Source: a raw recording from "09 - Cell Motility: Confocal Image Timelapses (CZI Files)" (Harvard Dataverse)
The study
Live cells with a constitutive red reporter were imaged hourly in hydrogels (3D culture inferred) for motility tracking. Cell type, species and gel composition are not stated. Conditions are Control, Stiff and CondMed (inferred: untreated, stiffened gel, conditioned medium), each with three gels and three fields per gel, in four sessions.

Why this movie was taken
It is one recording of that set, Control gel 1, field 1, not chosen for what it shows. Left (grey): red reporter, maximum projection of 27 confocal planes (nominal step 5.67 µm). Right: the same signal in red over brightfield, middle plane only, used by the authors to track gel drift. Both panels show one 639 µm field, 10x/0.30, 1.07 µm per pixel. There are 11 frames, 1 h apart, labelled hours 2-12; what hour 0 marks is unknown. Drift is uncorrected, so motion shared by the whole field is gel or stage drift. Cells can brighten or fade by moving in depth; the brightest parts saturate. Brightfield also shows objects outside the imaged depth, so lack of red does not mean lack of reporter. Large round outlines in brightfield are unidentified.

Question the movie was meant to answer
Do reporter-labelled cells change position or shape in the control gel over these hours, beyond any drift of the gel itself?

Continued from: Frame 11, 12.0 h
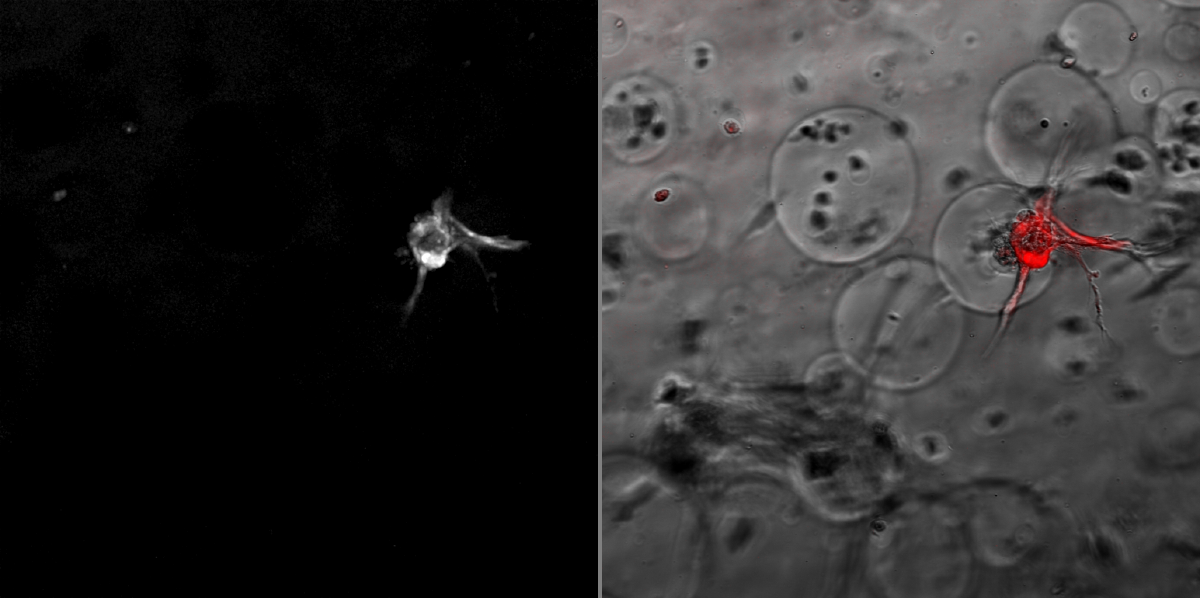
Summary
A reporter-expressing cell, or a tight group, sits in the gel with branched processes and a lobed centre. In other 3D matrices, such cells probe with actin-rich tips, grip through adhesions and pull by actomyosin, and matrix pore size limits movement of the body [PMC6158345]; none of these was measured here. At 2 h it was already spread, and it barely changed by 3 h. At 4 h one prong of the lower arm's forked tip had advanced about 5-10 µm while the other shortened slightly. By 5 h the reporter showed a compact centre with a saturated body, fainter upper arm and newly detectable side branch. The imaged depth shifted at that step: the gel jumped about 8 µm, the field refocused and unrelated particles gained or lost signal. Brightfield had shown the lobed centre and side branch since 2 h, so this was most likely a new view of an unchanged cell. From 5 to 12 h it persisted without visible division, arm fragmentation or clear migration. Balanced adhesion or matrix confinement could explain the standstill. Meanwhile an unlabelled, spindle-shaped object, probably a cell, travelled from beside the spindly structure to a large round outline between 8 and 12 h. The spindly structure's identity stays open.

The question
Largely answered for the one reporter-positive cell or group in view: it does not change position beyond gel drift. From 5 to 12 h its centre stays within about 2 µm of its place relative to the gel (compare 5, 7, 10 and 12 h). Its shape changes little: the only supported change is the small remodelling of one arm tip by 4 h. The apparent compaction between 4 and 5 h follows the depth shift, so true rounding in that hour is unsupported but cannot be wholly excluded. The shorter reporter signal at 10-12 h follows dimming, as haze fell at 10 and 12 h in other gels too. Movement in depth cannot be measured from these views. The gel does not forbid motility nearby, since an unlabelled, probable cell moved about 110 µm in four hours, though its depth and surroundings are unknown. One cell or group cannot represent the control condition.

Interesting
1. An unlabelled spindle-shaped object advances along its own axis at about 25-40 µm/h from 8 h, its tip reaches the large outline by 10 h and its body closes up behind by 12 h. It may be a cell crawling at a gel surface, within a gap or through softened matrix. Confidence is high that it moves, moderate that it is a cell, low on its route. A membrane label and a deeper stack would test this.

2. The 5 h change shows how a depth shift can mimic contraction: reporter appeared in a lobed body and side branch that brightfield already showed, while distant particles switched on together. Confidence is high that the depth shifted, moderate that the cell itself did not change. Fiducial beads and the original stack would settle it; membrane labelling would show whether the branch is continuous with the centre.

3. Round outlines enclose mobile particles, and several regions exclude the haze (5 and 7 h). They may be fluid-filled voids or droplets. The anchored cell or group overlaps the edge of one and the moving spindle stops at another, so cells may use these edges as an interface or meet them as obstacles. Confidence is moderate for loose contents, low for contact. Dye-labelled gel, tracer beads and 3D imaging would test this.

